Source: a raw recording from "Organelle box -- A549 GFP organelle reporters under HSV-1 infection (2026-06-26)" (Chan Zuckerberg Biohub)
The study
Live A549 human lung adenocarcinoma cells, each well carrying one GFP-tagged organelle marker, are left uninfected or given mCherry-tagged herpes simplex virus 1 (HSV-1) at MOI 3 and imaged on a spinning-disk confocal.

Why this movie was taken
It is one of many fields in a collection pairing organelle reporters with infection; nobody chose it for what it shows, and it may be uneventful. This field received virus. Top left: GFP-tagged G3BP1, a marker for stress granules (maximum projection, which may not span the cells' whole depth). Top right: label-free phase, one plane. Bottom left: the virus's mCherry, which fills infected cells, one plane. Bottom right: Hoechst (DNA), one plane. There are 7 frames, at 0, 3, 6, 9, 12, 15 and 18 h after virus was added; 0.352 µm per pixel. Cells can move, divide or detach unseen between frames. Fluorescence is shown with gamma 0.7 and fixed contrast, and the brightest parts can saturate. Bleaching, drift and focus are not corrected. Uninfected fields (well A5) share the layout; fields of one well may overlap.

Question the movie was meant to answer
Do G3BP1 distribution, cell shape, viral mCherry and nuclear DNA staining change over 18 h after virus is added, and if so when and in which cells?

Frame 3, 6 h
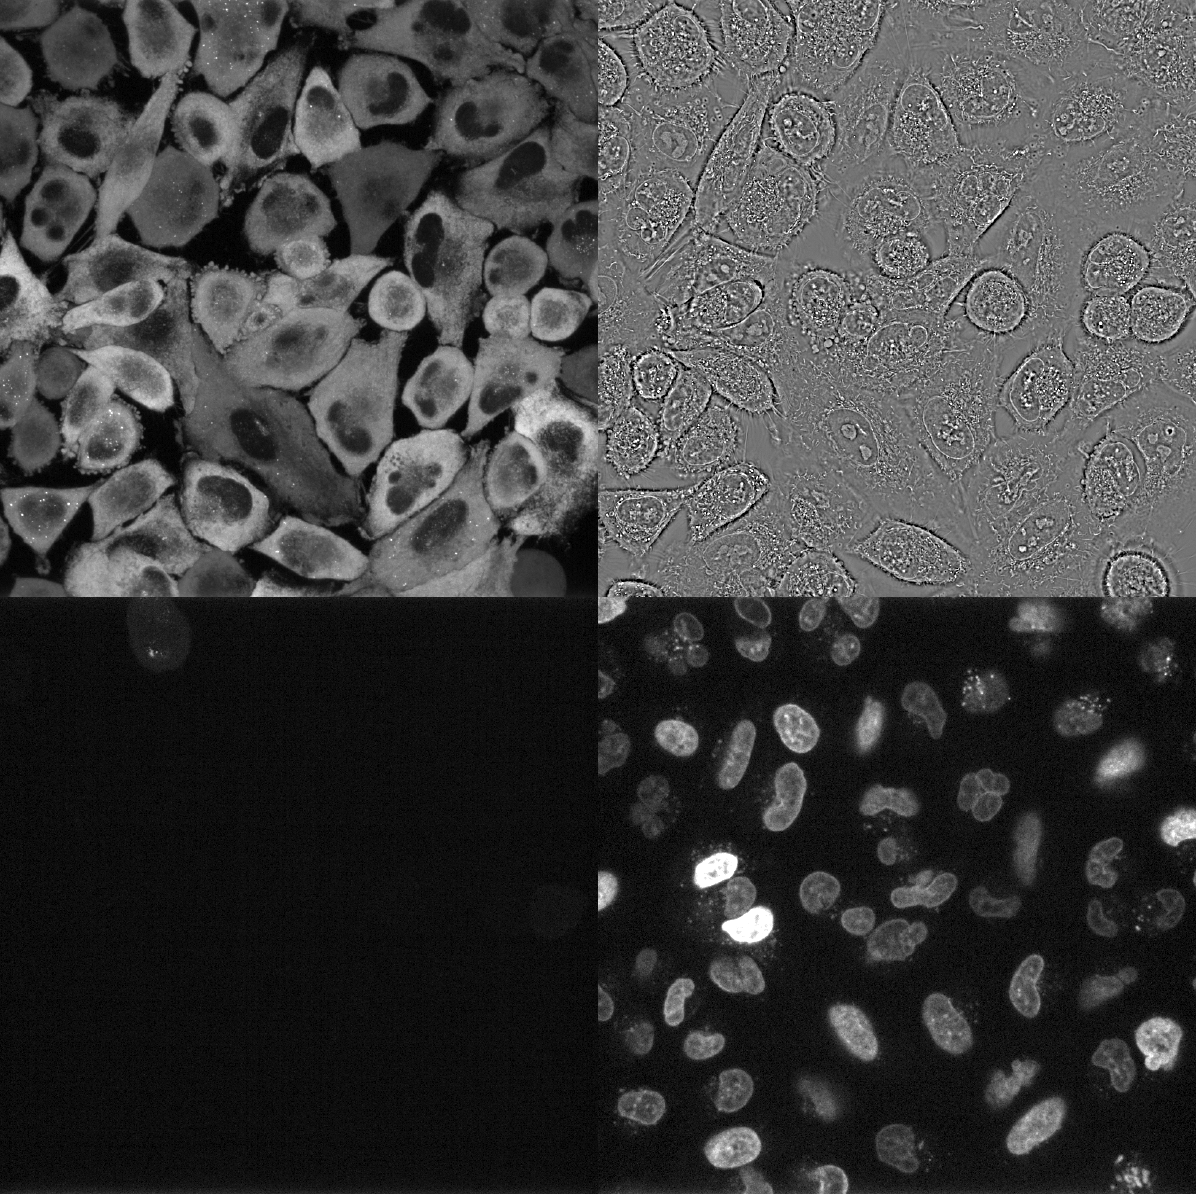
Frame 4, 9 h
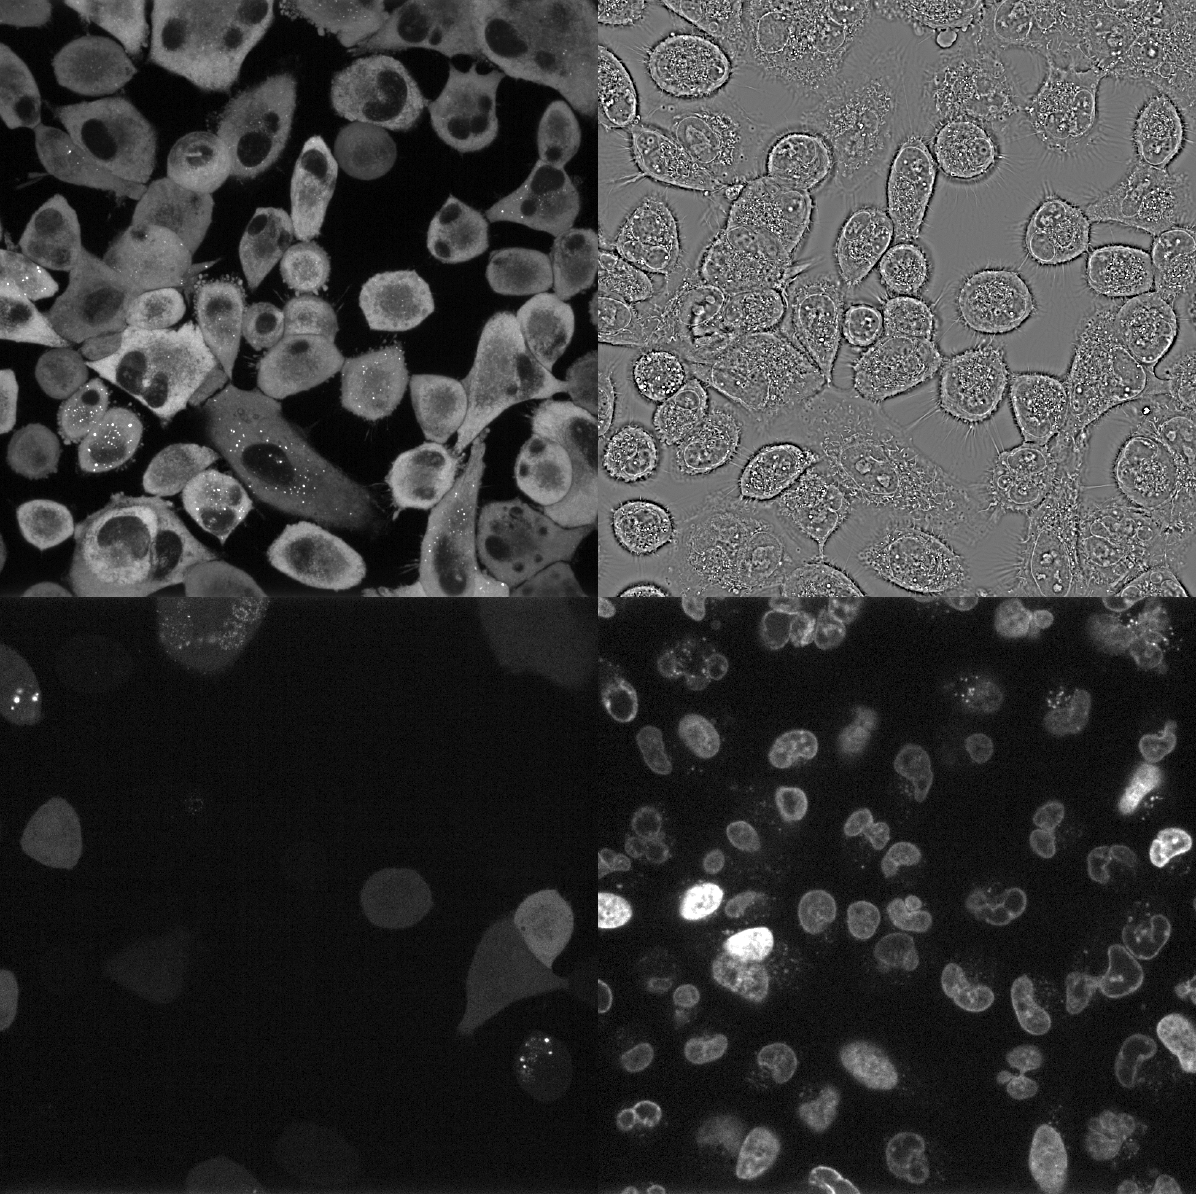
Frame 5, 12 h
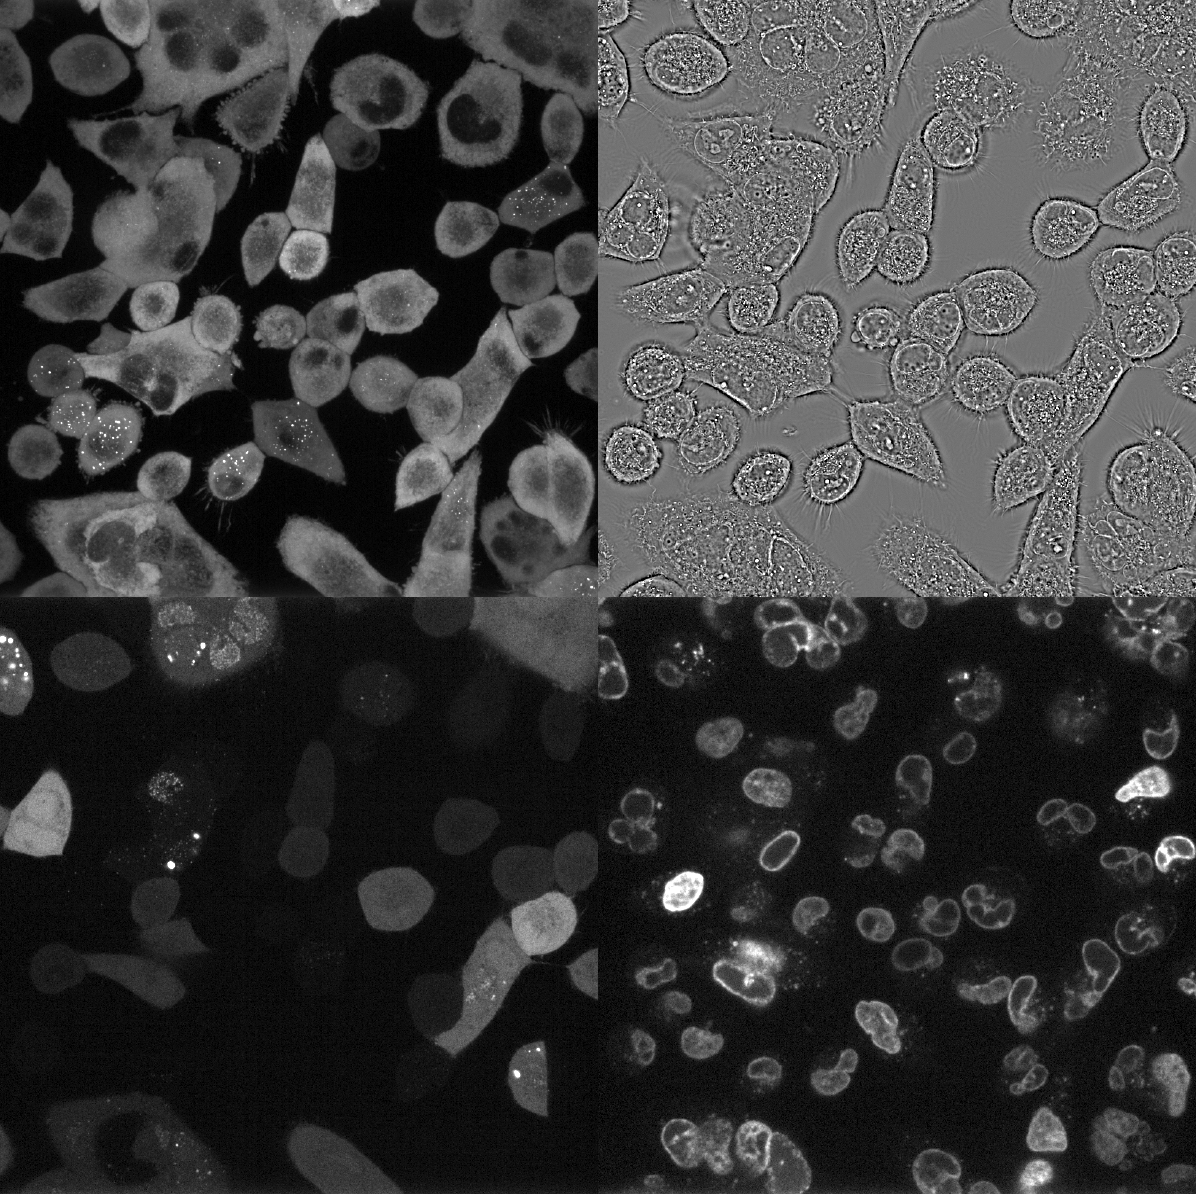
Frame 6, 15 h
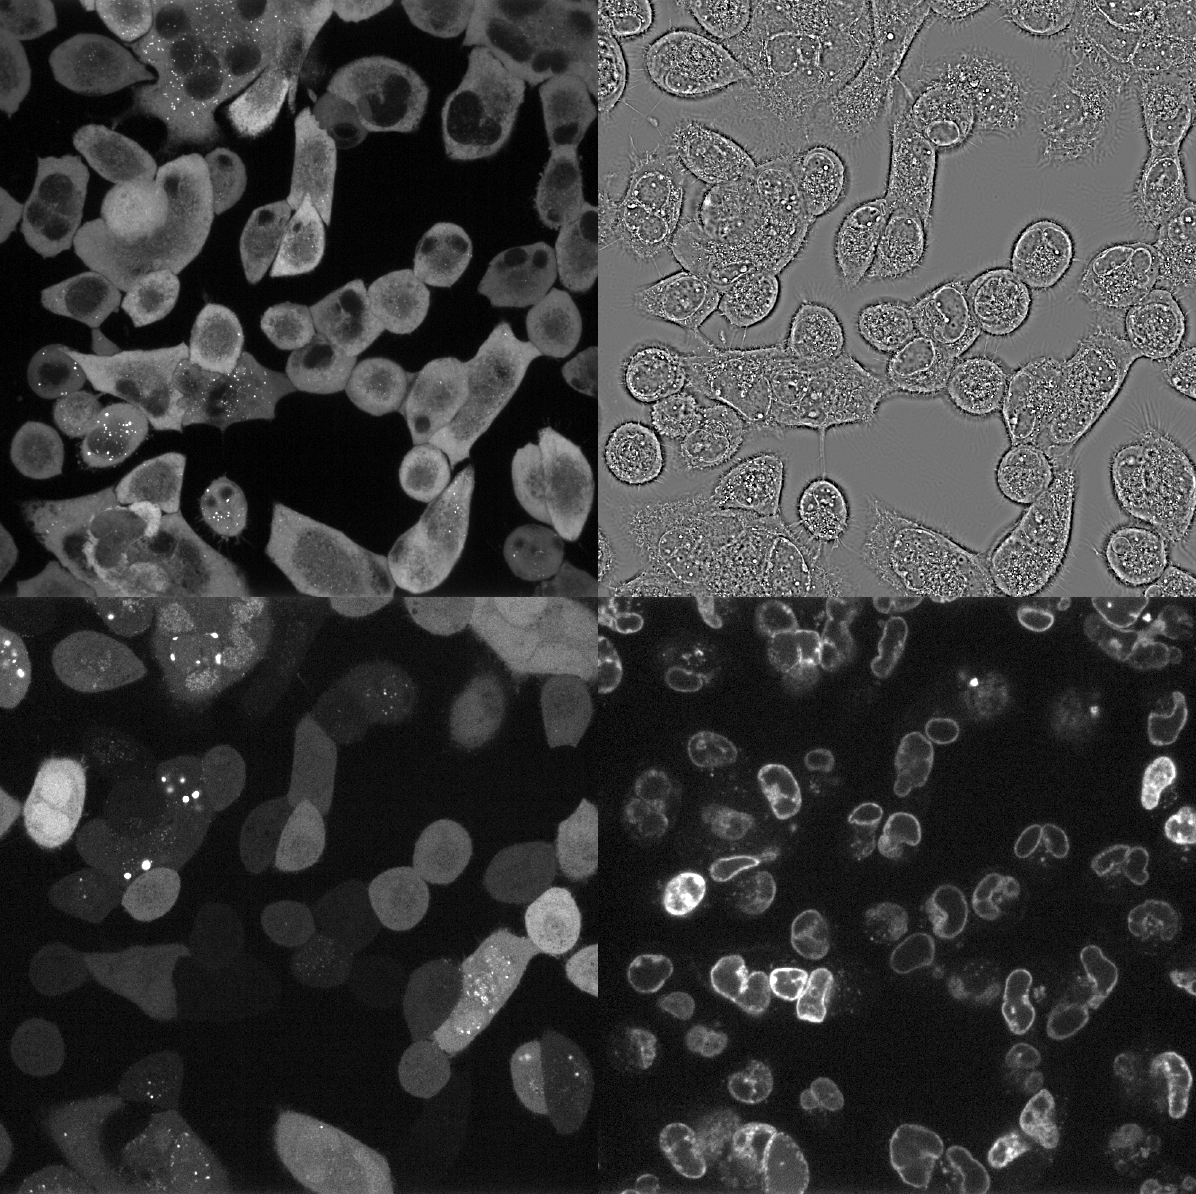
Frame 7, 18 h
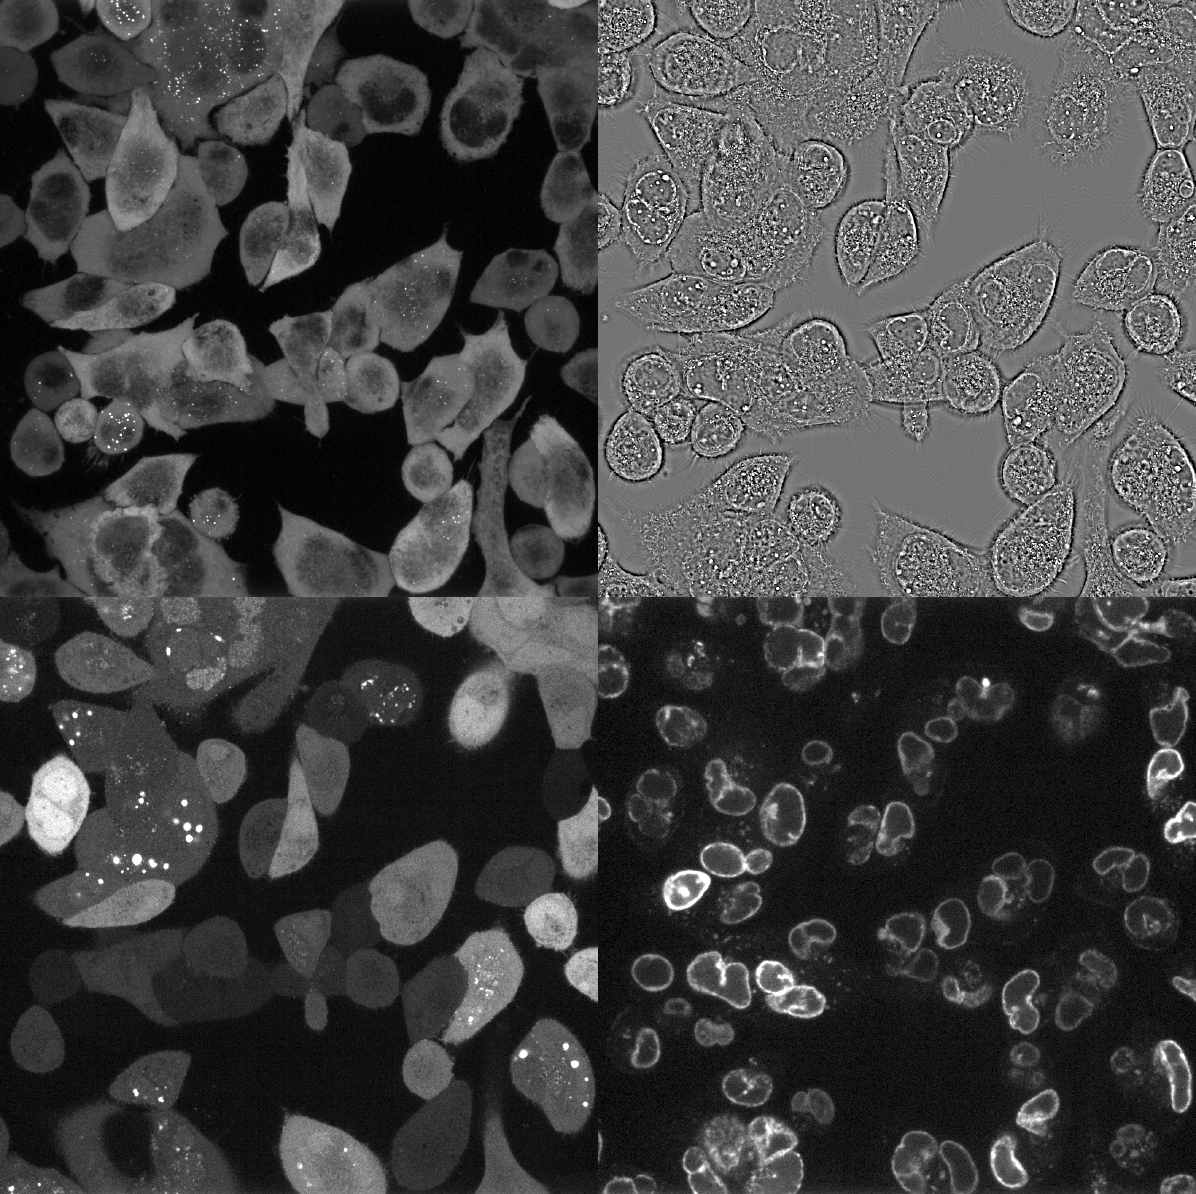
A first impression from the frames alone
Cells holding G3BP1 granules longest are among the few still without viral mCherry at 18 h. Seen: the left cell has bright G3BP1 puncta from 6 to 18 h. A second cell is granular from 9 h and becomes small and compact. Neither has clear mCherry at 18 h, when about nine-tenths of the cell area is positive. Known: HSV-1 restrains PKR signalling, and translational arrest would also block a viral reporter. Inference: these may be cells in which arrest holds back or aborts viral expression. Alternatively they are uninfected bystanders, or stressed cells that cannot make any new protein, mCherry included. Two cells cannot establish the link, but single-cell persistence for 12 h while neighbours turn positive is unusual.

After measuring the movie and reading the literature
Cells with G3BP1 granules make viral mCherry late
In four fields of HSV-1-exposed lung cells, only 2 of 15 mCherry-negative nuclei in cells with G3BP1 granules at 12 h became mCherry-positive by 15 h, against 37 of 50 without granules; why is untested.

What is missing comes first. Nothing in these movies marks viral genomes, ICP4, phosphorylated eIF2alpha or protein synthesis, and no pathway was perturbed. The proposed cause, translation arrest holding back the virus, therefore cannot be tested here. Only the association can.

The first reader noticed two cells that keep G3BP1 granules and stay without viral mCherry. Both are there, and a third granular cell beside the first is dark to 15 h. In the first two, mCherry is at background to 15 h and only 0.6-0.7 units above it at 18 h, when non-granular units have a median of 45. They are not unique: 16 nuclei in four fields were dark at 18 h, and 10 of these were not granular then.

I put the reader's own question to four infected fields from two wells. At 9 h, 0 of 44 granular units were mCherry-positive against 108 of 238 others; at 12 h, 7 of 30 against 210 of 288. By 18 h the gap was small, 44 of 50 against 278 of 288, and in one field it had reversed. Strong granules were rare in two uninfected fields from 6 h, 4 of 355 units against 83 of 1528, though the detector also flagged some uninfected cells at 0-3 h.

A snapshot cannot tell whether granules precede low expression or virus removes granules. Starting only from mCherry-negative nuclei, 2 of 15 granular units turned positive from 12 to 15 h against 37 of 50 without granules, and 6 of 30 against 39 of 69 from 9 to 12 h. The sign held at other thresholds and after allowing for GFP level and nuclear area. Nuclei are not independent cells, a third were not linked, and only two wells were seen, so the p values are optimistic.

Delay or abortion is undecided: at least three granular cells followed by eye turned positive, and about six stayed dark to 18 h. Some cells were granular after turning positive. Uninfected bystanders remain possible.

The maximum projection of GFP and single plane of mCherry could hide granules in tall positive cells and inflate the snapshot; the forward test is less exposed, but I could not check the raw stack.

There is no source paper. The nearest opened paper, PMC13431489, ties HSV-1-induced G3BP1 granules to lower translation. What is left as new is the per-cell timing link, not found in my searches. Decisive would be a puromycin pulse and ICP4 or genome staining of granular, mCherry-negative cells, with PKR or PERK inhibited.

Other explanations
1. Bystanders not yet infected, making granules in response to neighbours (about 25%). For: A, A2 and B lack an obvious hollow Hoechst ring at 18 h by eye; paracrine G3BP1 granules are known in feline calicivirus infection. Against: at MOI 3 few cells should escape, and at least three granular cells later turned positive. Not excluded.
2. Virus clears granules, so positive cells lose them (about 10% as sole cause). For: HSV-1 vhs, Us11, gB and ICP34.5 counter eIF2 kinases. Against: it does not explain slower conversion of cells starting negative.
3. General ill health or low expression capacity, with granules a by-product (about 10%). For: B shrinks. Against: some granular cells are flat and spread; GFP level and nuclear area do not account for the effect. No synthesis assay.
4. Artefact (about 5%). GFP is a maximum projection that may miss depth; mCherry is one plane. Granules missed in tall, rounded, mCherry-positive cells, or puncta of one cell projected onto another, could inflate the cross-section. The forward test starts only from negative cells and is less exposed, but the raw stack was not available to check. Display scaling does not explain dark cells beside bright ones. Three-hour sampling can miss short-lived granules.

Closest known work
Nearest, PMC13431489 (opened, passages): HSV-1 at MOI 1 induces GFP-G3BP1 granules in HT1080 through cGAS-STING-PERK, rising at 24-36 h; lower OPP incorporation goes with granules; UV-inactivated virus induces none. Same: HSV-1, GFP-G3BP1, granules tied to lower translation. Differs: the passages read give no per-cell link between granules and onset of viral expression; other cell line, later times. Left as new: only that timing association.
PMC6570482 (opened, passages): single-cell HSV-1 work; onset varies and antiviral signalling is confined to rare abortively infected cells. Differs: no granules in the passages read.
PMC12011305 (opened, passages): without ADAR1, HSV-1 triggers PKR/eIF2alpha arrest, including PKR activation in A549. Differs: population level, perturbed cells.
PMC8976915 (opened, passages): paracrine G3BP1 granules in feline calicivirus bystanders; the main rival.
PMC4810271 (opened, passages): review; granules do not accumulate with HSV-1 F and KOS and appear late with vhs-defective virus. The backbone of the present virus is not given.
PMC6821131 (opened, passages): vhs limits dsRNA; vhs-null mutants trigger PKR and granules in restrictive cells.
PMC9925369, PMC7307175 (not opened; abstracts only): PKR or RNase L driven granules restricting viruses.

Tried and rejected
The first spot detector counted edges and cytoplasmic texture (hundreds of spots in controls and at 0 h); stricter thresholds replaced it, but the 4-spot cut-off is still not granule-specific. Nuclear rim/core Hoechst ratio as an infection marker was rejected: control medians drift (0.60-0.72), it depends on rounding, and mCherry-positive nuclei scored no higher than negative ones (0.81-0.88 v 0.88-0.92), which also means it gave no support for calling the dark granular cells uninfected or infected. The 15-18 h forward test is too small (1/5 v 16/20, p 0.02; at least 8 spots 1/4, p 0.06). One logistic coefficient (-7.56) reflects complete separation (0/15) and is not an effect size. A claim in my first draft that most granular cells eventually turn positive was dropped: I had not counted it, and six dark ones argue against it. Two scripts failed and were fixed.

